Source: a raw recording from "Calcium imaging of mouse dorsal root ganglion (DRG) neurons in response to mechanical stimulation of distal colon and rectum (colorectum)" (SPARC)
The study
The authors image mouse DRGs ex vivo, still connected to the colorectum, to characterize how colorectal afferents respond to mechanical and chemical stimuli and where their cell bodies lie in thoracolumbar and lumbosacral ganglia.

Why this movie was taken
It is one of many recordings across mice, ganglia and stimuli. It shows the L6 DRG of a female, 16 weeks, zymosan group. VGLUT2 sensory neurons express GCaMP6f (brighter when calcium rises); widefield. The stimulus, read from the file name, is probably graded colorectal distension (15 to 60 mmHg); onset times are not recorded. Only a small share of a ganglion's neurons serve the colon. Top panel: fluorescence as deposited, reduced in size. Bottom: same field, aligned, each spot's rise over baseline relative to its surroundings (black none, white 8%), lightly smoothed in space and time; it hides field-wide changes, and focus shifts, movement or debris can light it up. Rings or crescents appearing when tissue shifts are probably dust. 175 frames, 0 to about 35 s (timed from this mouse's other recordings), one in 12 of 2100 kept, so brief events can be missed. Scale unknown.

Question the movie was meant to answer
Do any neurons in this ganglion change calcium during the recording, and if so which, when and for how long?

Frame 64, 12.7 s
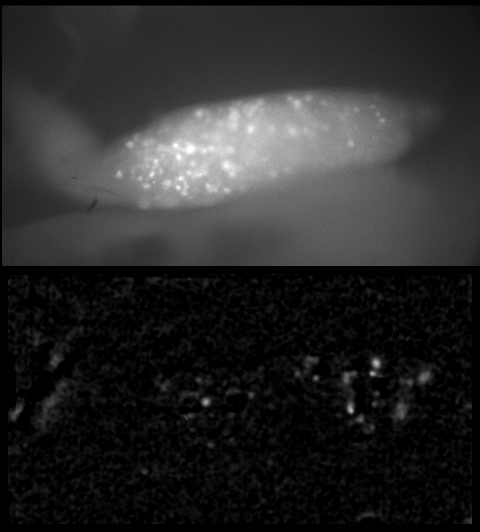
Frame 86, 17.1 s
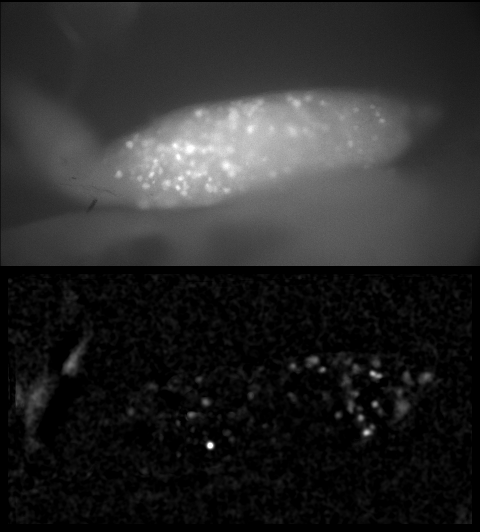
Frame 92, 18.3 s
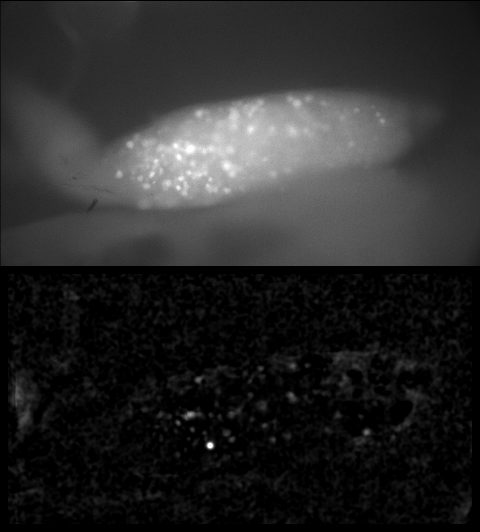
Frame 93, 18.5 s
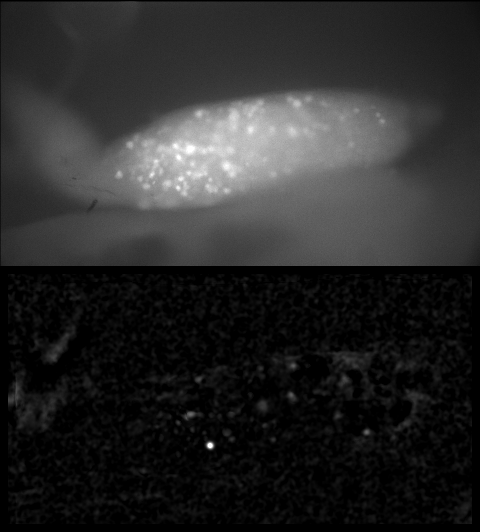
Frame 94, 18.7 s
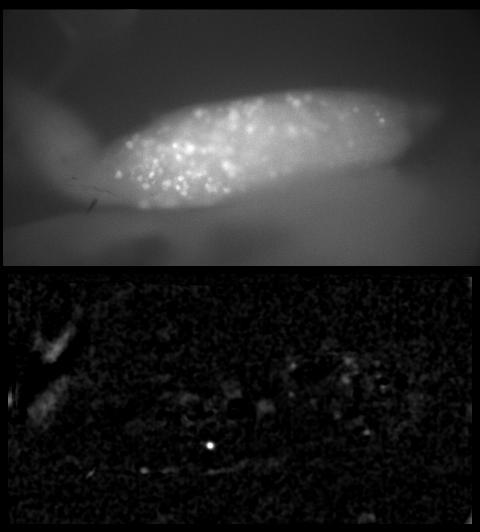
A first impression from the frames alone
One L6 neuron fires in repeated bouts that do not follow the pulls. Seen: this soma is silent at rest and through the first pull. It rises at about 12.7 s and holds to 20.5 s across a release and a new pull. It falls to about a quarter by 22.6 s while the ganglion is still, rises again from 23.0 to about 24.5 s, and returns as a compact spot at about 31.4 to 34 s with no pull. It has been both bright and dim in the pulled position, and neighbours do not follow it, so movement is a poor cause. Inference: ongoing bursting that starts and stops, perhaps zymosan-sensitized, driven by another organ, or injury discharge from the dissection. The first onset comes about 0.5 s after the second pull, so a triggered afterdischarge in the first bout is not excluded.

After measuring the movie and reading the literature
One gut-ganglion neuron fires apart from the stretches
In a mouse ganglion kept alive with its colon attached, one nerve cell brightened in irregular bouts that mostly ignored stretching of the gut, and in another recording it started five seconds before any visible sign of the stimulus.

What is missing comes first. No recording without a stimulus, no valve times, no nerve block and no valid saline L6 control exist here, so independence from the stimulus is judged from tissue shift, and cause is not judged at all.

Many cells at the right of this L6 ganglion brighten with the pulls. One soma at the lower edge of the crowded bright cells behaves differently. In the raw panel it is quiet through pull 1, climbs from 12.7 s to 19%, about 39 times its resting noise, stays up through a release and a new pull, falls to about a quarter while the ganglion is still, rises again at 22.9 s before the next release, and returns at 31.4 s. It is a compact spot with a fixed centre, and 0 of 275 control spots match it. The one-in-12 frames and our smoothing of the lower panel cannot create this: I measured the upper panel, bouts last many frames, and no frames repeat. Sparse frames could hide brief events and blur onset times by about 0.2 s.

Does it follow the stimulus? Against independence: its three onsets lie 0.5, 0.5 and 1.3 s from some movement edge, closer than chance in 91% of shuffles (p=0.09; p=0.64 for pulls alone), and in shear one small further rise comes 0.6 s after the shift. For it: only 1 of 8 distension pulls is followed by an onset within 1 s. In the shear recording the cell turns on 5 s before the tissue shifts, while 7 of 7 stimulus-responding cells checked stay flat until 6.6-7.2 s, and it stops long before the shift ends. It is silent in both Lyr2 recordings; its own signal injected there with more blur than the real focus difference would have shown as 11%, against an actual maximum of 1.5%. I put ongoing discharge not driven by the stimulus at 80%. The first bout alone may still have been triggered.

A second soma, already bright at the start of the Lyr2 distension movie, ignores three pulls and returns 2.9 s into the fourth. That makes two cells in one ganglion of one mouse; I claim no wider group. The search flagged other spots I did not follow up.

Seen: the calcium bouts and their timing. Inferred: firing. Untested: origin, organ, injury, zymosan.

The source paper text has no hit for spontaneous or ongoing activity and uses other mice. The nearest known result I opened, PMC11017743, already images spontaneous activity in DRG somata of inflamed mice. What is left as new is an example in a colon-attached L6 ganglion, useful mainly as a warning that such a cell can pass as stimulus-evoked.

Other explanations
1) First bout triggered by pull 2, as afterdischarge, or bouts 1-3 biased by movement edges. For: lags 0.5, 0.5 and 1.3 s, p=0.09. Against: onset 5 s before any shift in shear; 0 onsets to 4 Lyr2 pulls. As the whole explanation about 10%; for bout 1 alone still open.
2) Movement or focus artefact: <2%. For: the largest pull blurs the field and some control spots drift up to about 4% downward; many candidate spots in the unbiased search only follow focus. Against: compact fixed spot, 39 SD, changes at constant position, 0 of 275 controls match.
3) Colorectal mechanoreceptor with irregular coding: about 5%. Against: pre-shift onset, silence in two recordings.
4) Untimed stimulus before the recording, or spontaneous motility of the colon or another organ: not excluded; this would be a cause of the stimulus-independent firing. The record lists only colorectum, nerves and ganglia as harvested.
5) Injury discharge or zymosan sensitization: possible causes, untested.
Is the Lyr2 silence only focus? Injecting the soma's own signal into the two Lyr2 movies gives 16-17% unblurred, 11% after a blur stronger than the real focus difference (sharpness 3.80 against 4.89 and 4.53 measured), and about 3% even at 4 px blur; the actual maxima are 1.3 and 1.5%. So a comparable bout would have been seen, unless the soma itself is much deeper than its neighbours.

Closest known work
PMC11017743 (opened, passages; nearest): GCaMP6s imaging of spontaneously active L4 DRG neurons in CFA and arthritis mice, with lidocaine on the nerve to identify them. Same: spontaneous calcium activity in single DRG somata in inflammation models. Differs: in vivo, paw and joint, many cells, controls. Left as new here: one or two example cells in an ex vivo L6 ganglion attached to the colon, during colorectal stimulation.
PMC12140901 (opened, passages): sporadic clustered firing of neighbouring DRG neurons after nerve injury. Differs: clusters; here a lone soma.
PMC6513768 (opened, keyword passages): same lab, colorectal DRG recording, evoked classes; no hit for spontaneous or ongoing.
PMC7991386 (opened): source method paper, evoked responses only.
Ongoing discharge in colonic afferents from electrophysiology: established knowledge, not checked here.

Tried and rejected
Movement: ring spots, 275 random spots, sharpness and shift; rejected. Clean statistical separation from movement edges: tested, not obtained (p=0.09 for closeness, n=3). Wider population claim: an unbiased search over six registered movies returned 91, 76, 34, 14, 53 and 1 candidates, of which many with activity outside the stimulus look like focus-following bright cells, since they are brightest when the field is sharp (inference); the search also flags other spots active before or after the stimulus that I did not follow up, for example (378,144) in Lyr1 shear, still bright late. So two cells is not a census. Small rises at 26.7 and 28.4 s: diffuse, not claimed. Zymosan L6 of another mouse: soma (266,70) rises late in the last pull and outlasts it, ambiguous with afterdischarge. Zymosan causation: untestable.

